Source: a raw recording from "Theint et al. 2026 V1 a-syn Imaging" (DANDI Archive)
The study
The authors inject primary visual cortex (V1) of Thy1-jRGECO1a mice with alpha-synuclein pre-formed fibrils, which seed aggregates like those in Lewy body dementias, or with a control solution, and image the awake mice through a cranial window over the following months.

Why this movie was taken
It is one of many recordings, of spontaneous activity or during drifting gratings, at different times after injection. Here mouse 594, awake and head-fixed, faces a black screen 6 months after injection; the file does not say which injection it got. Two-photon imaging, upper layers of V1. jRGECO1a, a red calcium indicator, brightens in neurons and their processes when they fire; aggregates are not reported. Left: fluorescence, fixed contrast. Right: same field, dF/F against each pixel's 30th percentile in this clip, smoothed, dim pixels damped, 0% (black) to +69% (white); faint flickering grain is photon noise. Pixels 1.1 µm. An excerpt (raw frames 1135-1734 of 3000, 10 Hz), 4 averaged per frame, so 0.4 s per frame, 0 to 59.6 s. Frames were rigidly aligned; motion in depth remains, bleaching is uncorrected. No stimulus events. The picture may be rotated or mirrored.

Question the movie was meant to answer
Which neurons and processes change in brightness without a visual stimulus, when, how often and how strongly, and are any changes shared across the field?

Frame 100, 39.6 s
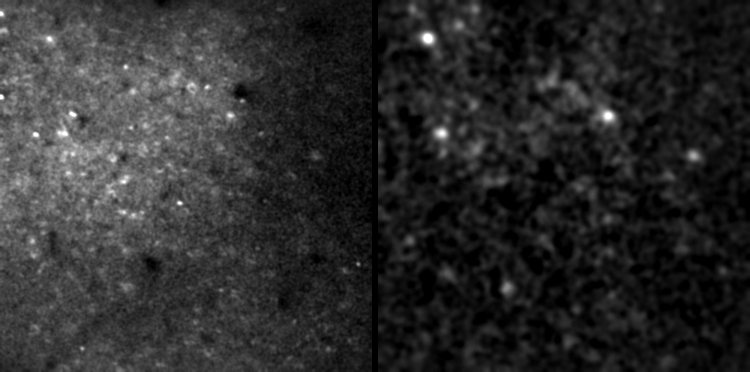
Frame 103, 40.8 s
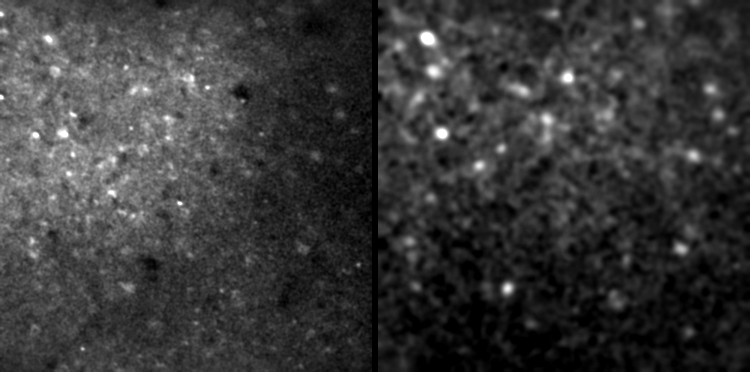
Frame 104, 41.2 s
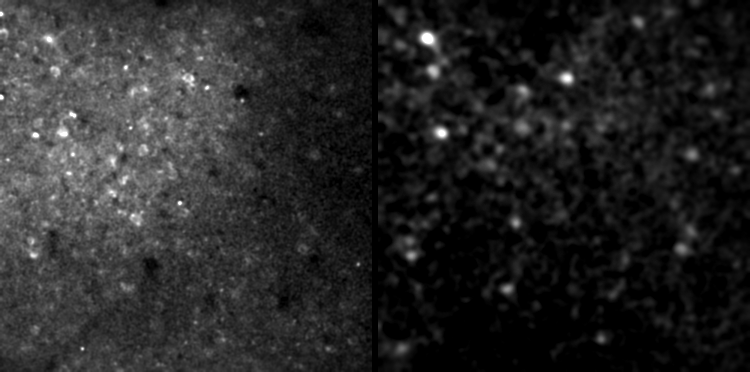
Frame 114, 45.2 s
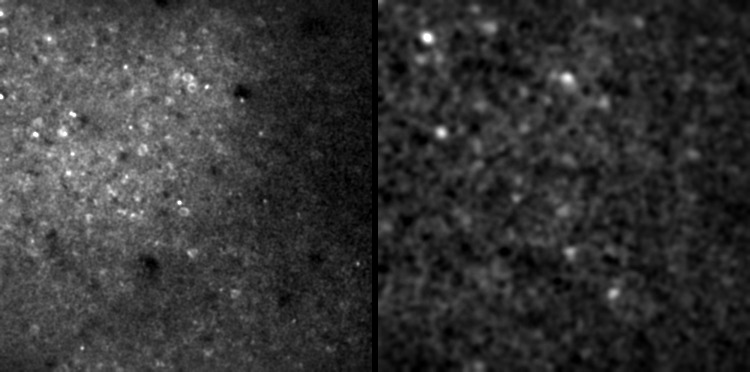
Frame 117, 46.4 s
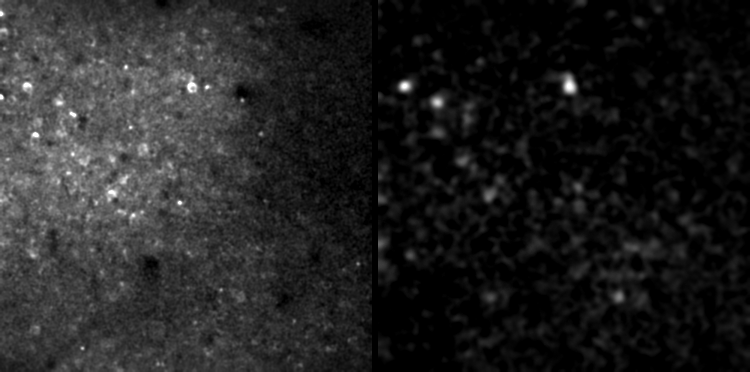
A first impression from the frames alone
A co-persistent trio stays active for seconds, through field-wide silences. Most transients lose over half their signal in one 0.4 s frame. Two compact-body cells are both strong at 39.6 s and still raised at 40.8, 41.2, 42.4, 44.0, 45.2 and 45.6 s. A third cell between them is raised from 40.8 to 42.4 s and weakly at 44.0 s. At 42.4 s they are the main sources beside a dark stretch of neuropil, and the notes find the corner cell still raised in the 42.0 s trough. By 46.4 s none of the three stands out. With an indicator half-decay below 0.2 s, this requires continued spiking or sustained calcium. Inference: a small, locally persistent ensemble partly independent of the field-wide drive, a different cell class such as tonically firing cells, or cells with altered calcium handling. The corner cell also fired briefly at 14.8, 24.4-25.2 and about 31.2 s, so its long episode is a change of mode. The notes treat these cells separately and do not explain the shared onset and end.

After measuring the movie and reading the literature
One cell outlasts dips; three-cell group is doubtful
Three cells in a mouse's visual cortex did brighten for seconds, but 16 other, mostly weaker, sources were often active in the same seconds and only one of the three stayed bright whenever the whole field dimmed, so this is more likely an ordinary active spell than a special trio.

Only one of the three cells does what the title says, and the test that would decide the matter, recurrence across all 3000 raw frames, cannot be run here.

The brightening itself is real. The corner cell A jumps from 7 to 84% in one frame and stays above four noise units for 16 frames; C starts in the same frame. B begins two frames later and is gone by 44.8 s. In the field-wide dips C falls to 11-13% and B to 2-9% in the second, while A holds 25-43% at the low points. A alone, of 276 sources, stays up in all four trough frames.

The trio has company. Of 273 other sources, 16 were active in at least half of the same frames, against 12 at the 95th percentile of shifted data. This rests on a lenient criterion: the movie's maximum exceeded chance in 6 of 9 threshold settings and never at the strictest signal level, and the frame-100 window did in 3 of 9. The sustained sources are scattered, and C's best partner is a cell across the field (r 0.74) rather than A (0.69). Outside the episode the three are uncorrelated. Yet A and C still correlate at 0.60 after the population mean is removed, which speaks for some drive of their own. By one criterion, 4 of 5 other movies also show a surplus of co-sustained sources.

Depth motion alone does not produce it: focus-matched frames outside the episode show less than half the signal in 18 of 19 sustained sources. It may shape amplitudes. One static component follows A (r -0.47), and removing five components leaves A at 4-13% in frames 106-108. So A's level in the first trough is less secure than its episode. Four-frame averaging hides single bursts and could join them into a smoother plateau, but cannot make a rise over 16 averaged frames; rigid alignment leaves depth motion. The 60 s excerpt makes a single episode look special. Clipping lowers peaks only.

Slow clearance is unlikely for C, which falls from 66 to 11% in two frames, and A's earlier transient decays normally; reported half-decay is 110-180 ms. Continued spiking is inferred.

The best account, at about 65%, is a spontaneous active spell recruiting scattered cells, of a kind with known spontaneous ensembles. Whether movement or arousal caused it is untested. Cell class and synuclein are untested; the injection is unknown and the source paper could not be opened. What is left as new is one cell, once.

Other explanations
1. Small ensemble with drive of its own (A and C, B loosely): about 15%. For: A-C same-frame onset, partial r 0.60; AB partial 0.35. Against: one episode, cells picked for it; no correlation outside; C and B fade in troughs; distant cells fit C better. Recurrence over 3000 frames is the needed test and cannot be run.

2. A alone in a prolonged firing mode or of another cell class: about 10%. For: 1 of 276 up in all four trough frames, only run of 12 frames or more. Against: its earlier transient decays normally (95, 84, 58, 20%); one episode; similar runs exist in 2 of 5 other movies. Compact shape may be a soma cut near its cap.

3. Altered slow calcium handling: about 3%. C falls 66 to 11% in two frames and recovers, so clearance is fast in C. Injection unknown.

4. Focus shift alone: about 5%. Against: focus-matched frames outside the episode give under half the episode mean in 18 of 19 sustained sources (3 or 6 components); seven puncta changed under 1.2 sd; static correlation 0.821 vs 0.827. For: whole-image correlation dipped to 0.77-0.78 at frames 102-103. Static component 3 moved -1.5 sd in the episode and correlates -0.47 with A; with six components A's matched value rises to 23% (vs 55%). Regressing out five components leaves A at only 4-13% in frames 106-108 and C at 4% in frame 106, though 39-52% (A) and 32-51% (C) at frames 100-104. So focus may set part of the amplitude, including part of A's persistence. The needed z-stack does not exist here.

5. Noise, display or saturation: under 2%; clipping cannot create the episode.

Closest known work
Nearest opened: PMC8376248 (passages). Same: spontaneous ensembles, stable or transient, in layer 2/3 of awake mouse visual cortex, with some cells correlated with locomotion. Differs: GCaMP6, blue screen, no fibrils; episode length in seconds not located. Left as new: only that one cell (A) outlasted two field dips in one clip.

PMC5030095 (passages): 28±4% of V1 excitatory neurons locomotion responsive in darkness. Same: a minority can rise with movement in the dark. Differs: running was measured.

PMC6181368 (passages): Thy1-jRGECO1a half-decay 110-180 ms, nuclear export signal, no nuclear filling seen. Supports renewed spiking; not about ensembles.

PMC8643497 (passages): nine months after striatal fibrils, more S1 activity and higher correlation during whisking, unchanged kinetics. Differs: area, seeding route, group comparison.

PMC11630621 (abstract only): cholinergic plateau potentials and persistent firing in rat prefrontal layer 2/3 slices; possible mechanism, untested here.

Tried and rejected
- All three persist through silences: rejected, 1 of 3.
- Shared onset and end of all three: rejected, 2 of 3.
- Spatial clustering of sustained sources: none, p 0.33.
- Focus alone: rejected by matched frames in 18 of 19 sources; component regression leaves it open as a contributor. Frames 14-15 are flagged as most disturbed (0.74), so the proxy responds to image change, but it is not calibrated in depth.
- My own first claim of a clear field-wide surplus: weakened, it fails at z>4.
- Pairwise shift tests (AB and AC reported as 0.000, BC 0.015): set aside as the cells were chosen for this episode, but they do go against a pure-chance reading.
- Searches for prolonged calcium events and fibrils found no report of such a trio.
- The full recording and a z-stack, both needed, were unavailable.

